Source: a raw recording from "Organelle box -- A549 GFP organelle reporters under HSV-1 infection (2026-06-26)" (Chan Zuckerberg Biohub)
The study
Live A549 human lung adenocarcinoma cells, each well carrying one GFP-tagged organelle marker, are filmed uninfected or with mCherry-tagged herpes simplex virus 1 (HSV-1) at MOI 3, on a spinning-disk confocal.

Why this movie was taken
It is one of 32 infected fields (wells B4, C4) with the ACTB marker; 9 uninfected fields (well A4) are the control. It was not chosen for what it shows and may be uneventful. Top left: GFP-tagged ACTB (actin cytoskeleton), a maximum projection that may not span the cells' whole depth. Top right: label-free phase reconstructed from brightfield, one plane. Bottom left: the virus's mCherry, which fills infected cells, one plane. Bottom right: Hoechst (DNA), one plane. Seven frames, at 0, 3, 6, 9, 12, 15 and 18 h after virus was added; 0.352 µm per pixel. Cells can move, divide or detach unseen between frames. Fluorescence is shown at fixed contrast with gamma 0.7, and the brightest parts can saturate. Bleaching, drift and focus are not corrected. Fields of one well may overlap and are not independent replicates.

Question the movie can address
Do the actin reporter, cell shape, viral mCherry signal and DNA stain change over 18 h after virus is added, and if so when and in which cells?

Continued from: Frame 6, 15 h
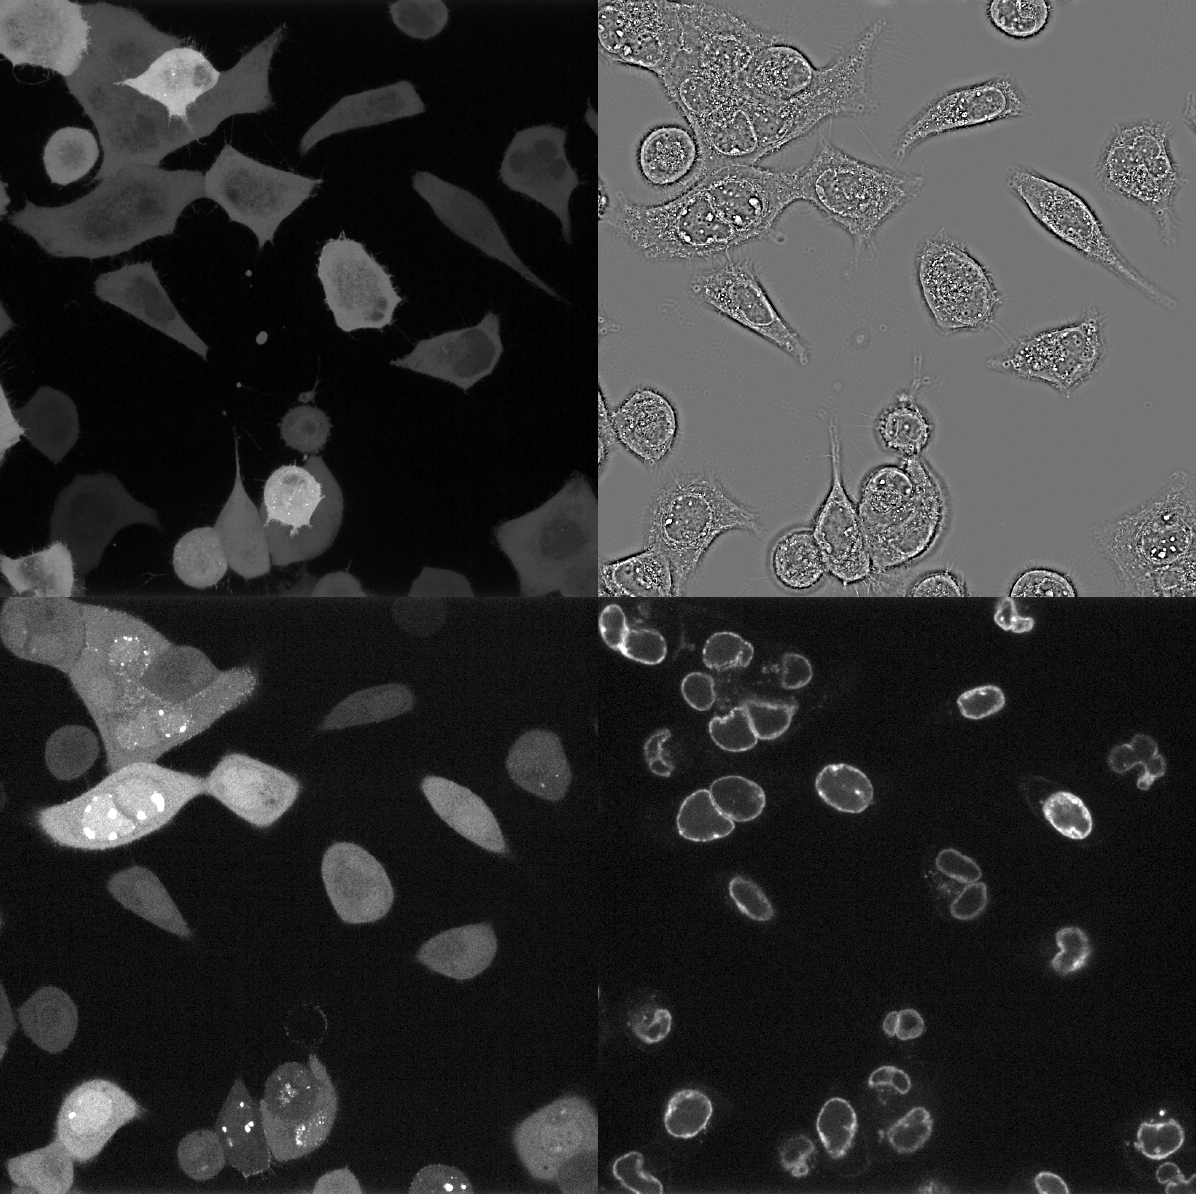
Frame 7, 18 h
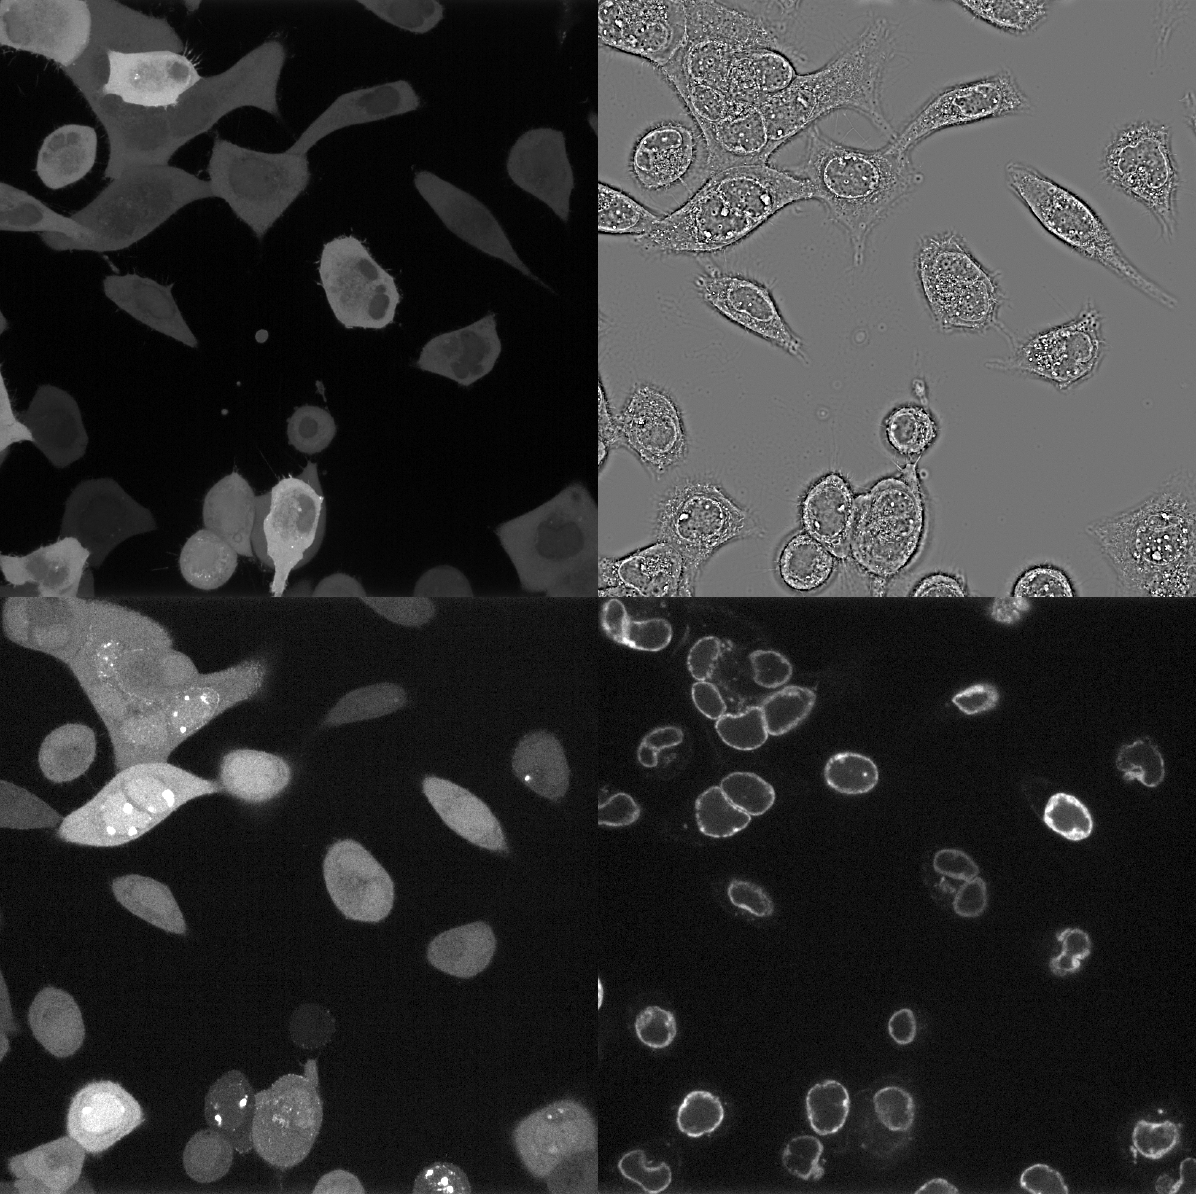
Viral gene expression is still advancing in late cells but appears to be levelling off in the binucleate cell, whose nuclear puncta no longer enlarge. The respread cell near the lower edge is still rising and is now the brightest over its nucleus, so there is no shared plateau. The round cell beside the upper cluster has brightened, and the small round cell in the lower group, dark inside at 15 h, now has faint mCherry and a smoother surface. Several rounded, crumpled nuclei have become smoother, Hoechst-rimmed ovals, consistent with continuing replication-compartment growth.

Adhesion is changing in both directions. The round cell at the top edge has spread, and nuclear GFP-ACTB exclusion has sharpened in several cells, probably because they flattened. In the lower group, a tailed cell has retracted its process and become oval.

The mCherry sheet persists, with its nuclei rearranged. However, the strong GFP-ACTB cells on it and in the lower group keep sharp reporter boundaries. In the lower group this is so even though mCherry has become even across the contact and the neighbour's large puncta are no longer visible, which may reflect overlap or a changed plane. Soluble actin should mix after fusion, so overlap is likelier for these two; merging of the other cells in the sheet is supported by its even GFP-ACTB but not proven. Most infected cells remain attached at 18 h, without obvious widespread lysis.

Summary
HSV-1 delivers its genome to the nucleus, where viral transcription and replication reorganise host chromatin, while the actin cytoskeleton supports cell shape and adhesion. At 0 h these A549 cells were mostly well spread, without detectable mCherry. By 3 h many had contracted or rounded, trailing probable retraction fibres, while mCherry was barely detectable in two cells and Hoechst rims were appearing. Cell cover fell from 57% to 41% of the field at 3 h and 30% at 6 h, then stayed near 31–33%. About a dozen cells were clearly positive at 6 h. From 9 h many infected cells regained some adhesion, so rounding was often reversible and wasn't a sign of imminent death, but others contracted meanwhile and the lost cover was not regained. mCherry rose unevenly and reached nearly all visible cells by 18 h; it levelled off in the bright binucleate cell while a later cell overtook it. Chromatin moved to the nuclear edge around darker interiors that became smoother and often larger, consistent with viral replication compartments (PMC6832731). Bright mCherry assemblies formed over some nuclei. GFP-ACTB stayed mostly diffuse, although shape and protrusions changed repeatedly. Most cells remained attached, without obvious widespread lysis.

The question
Yes for timing, only partly for cause. All four readouts change. Shape changes first and most abruptly by 3 h; partial recovery begins in one cell at 6 h and is common at 9–18 h. mCherry is barely visible at 3 h, clear at 6 h and nearly universal by 18 h, with large differences between cells. Clear Hoechst rims mark 3 of 28 measured nuclei at 3 h, 11 of 26 at 6 h, 14 of 25 at 9 h and 21 of 26 at 12 h, and predominate thereafter. GFP-ACTB follows contraction, retraction fibres and respreading, but no lasting filament rearrangement is resolved; its nuclear exclusion weakens mainly in rounded cells and persists in a cell that stayed spread, so thickness is the likelier reason. Three uninfected fields show none of this: they gain cover throughout (from 45–57% to 86–92%), form no comparable rims and show no mCherry, and dividing cells appear in some. Two other infected fields, one from each infected well, contract by 6 h and form rims as this one does. Contraction is therefore tied to virus exposure, although all the controls share one well and entry, viral expression and other inoculum effects can't be separated. Three-hour gaps leave some cell identities and the order of events uncertain.

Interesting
1. Some cells apparently respread into their old footprints. The spindle cell at 0 h and the elongated cell at 9–18 h nearly match in place, axis and bright nucleus; a curved cell near the top also recovers its outline by 15 h. Residual adhesions or retraction fibres may guide this, and viral pUL7–pUL51, which stabilises focal adhesions in infected fibroblasts (PMC5215335), may help. Confidence is moderate; frequent imaging with paxillin, including uninfected cells, would test it.

2. Nuclear mCherry assemblies don't simply follow expression. At 15 h the tailed lower cell has bright puncta but little diffuse signal, while the elongated cell has the reverse. From 9 h at least 95% of the punctum area lies over nuclei. This could reflect infection stage or protein aggregation, as seen with some tagged capsid proteins (PMC3432071). The difference is clear, its cause isn't; co-staining for ICP8, capsid and nuclear bodies would help.

3. Chromatin change can precede the reporter. Three nuclei at 3 h and three at 9 h have rims stronger than any in the uninfected fields while their mCherry is at or only a trace above background; all became positive in later frames. At 15 h the small round lower cell repeats the pattern, with faint signal following at 18 h. The rim may report infection before enough mCherry has accumulated. Confidence is fairly good for the order, since several cells agree, but not for the cause; ICP4 and viral DNA labelling in tracked cells would test it.

